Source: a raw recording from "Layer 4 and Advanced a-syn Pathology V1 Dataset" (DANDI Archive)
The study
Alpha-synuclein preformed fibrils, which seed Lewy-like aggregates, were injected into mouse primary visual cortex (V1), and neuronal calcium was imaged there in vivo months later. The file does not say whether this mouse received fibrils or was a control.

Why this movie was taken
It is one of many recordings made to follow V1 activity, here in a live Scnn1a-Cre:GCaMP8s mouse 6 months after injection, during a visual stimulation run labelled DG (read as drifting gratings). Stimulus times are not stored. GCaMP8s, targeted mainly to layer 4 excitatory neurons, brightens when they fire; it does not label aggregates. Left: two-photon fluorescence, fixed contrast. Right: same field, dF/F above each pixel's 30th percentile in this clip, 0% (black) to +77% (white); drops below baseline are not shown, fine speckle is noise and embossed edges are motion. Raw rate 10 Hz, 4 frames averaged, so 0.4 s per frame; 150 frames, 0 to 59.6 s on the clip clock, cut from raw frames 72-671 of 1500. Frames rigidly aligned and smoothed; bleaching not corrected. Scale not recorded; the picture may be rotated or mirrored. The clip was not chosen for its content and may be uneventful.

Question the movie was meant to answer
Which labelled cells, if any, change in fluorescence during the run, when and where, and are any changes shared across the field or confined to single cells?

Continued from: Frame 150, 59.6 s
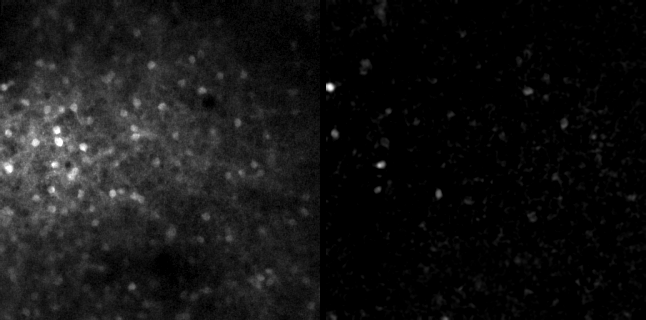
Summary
Excitatory neurons of mouse V1, mostly layer 4, pass thalamic visual input to other cortical layers. Firing admits calcium, which brightens GCaMP8s, so lasting signals probably mean repeated firing. Throughout the clip, small, changing sets of neurons responded while most stayed near baseline. Scattered cells active at 0.0 s gave way to others by 5.2 s. One cell gave an isolated response at 14.0-15.6 s, and several widely spaced cells overlapped at 18.0-19.2 s. Two distant somata rose and declined together at 26.4-30.8 s, but only one brightened again at 33.2 s. Five cells were recruited within 0.4 s at 41.6 s, then a local group at 44.4-47.6 s. A lower-edge soma and two outer-edge cells stayed bright to 51.6 s, and the same cells returned together at 57-59.6 s. The neuropil background rose and fell repeatedly, over a range of about 40%, while the contrast of resting somata changed far less. Shared synaptic or axonal activity is therefore the likelier source of most swings; clear defocus occurred only briefly, near 4.0-4.8, 8.8, 28.4-28.8 and 46.8 s.

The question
Mostly. The movie clearly shows individual somata changing: the lower-margin pair at 19.2 s, the upper-margin and lower-field cells at 28.4 s, scattered survivors at 42.8 s and the field-edge cell at 59.6 s. The last two frames are especially convincing because surrounding neuropil is near or below baseline. Some somatic responses overlap across the field or within a local group, but their onsets and durations differ. Shared change is also present: the background swings nearly together, by similar proportions in dense and sparse areas. The swings favour a period of about 4 s, which also appears in four other grating recordings, two from this mouse and two from others, but not in one spontaneous recording from another mouse. This suggests, without proving, that the stimulus cycle drives them; movement or arousal evoked by the stimulus could contribute. Without stimulus times or treatment identity, grating tuning and effects of alpha-synuclein cannot be judged.

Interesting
1. A group of neurons beside and within the dense region was active together at about 47-52 s and again at 57-59.6 s, with members joining at different moments. They may form an ensemble with shared input or connections; coactive ensembles occur in spontaneous and evoked activity of mouse visual cortex (PMC8376248). Confidence in the recurrence is high, low for its cause. Motion-corrected traces aligned to repeated gratings, plus spontaneous runs, would test this.

2. Some somata stayed bright for seconds, notably at 47.6-51.6 s and 57.2-59.6 s. Prolonged firing is likely; slow calcium clearance or altered excitability is possible. Confidence in persistence is high, but low for any link to pathology. Targeted electrophysiology with imaging, compared between fibril and control mice, could separate these.

3. Field-wide neuropil pulses recurred at roughly 4 s intervals, for example at 52.0 and 54.8 s within the final rise. In mouse V1 layer 2/3, neuropil responds to gratings more reliably than single cells and is highly coherent over at least 200 um (PMC5519560), so stimulus-driven input is plausible. Confidence is moderate for a neural origin, low to moderate for stimulus locking. Stimulus logs, a calcium-independent reference label, and running and pupil records would decide.

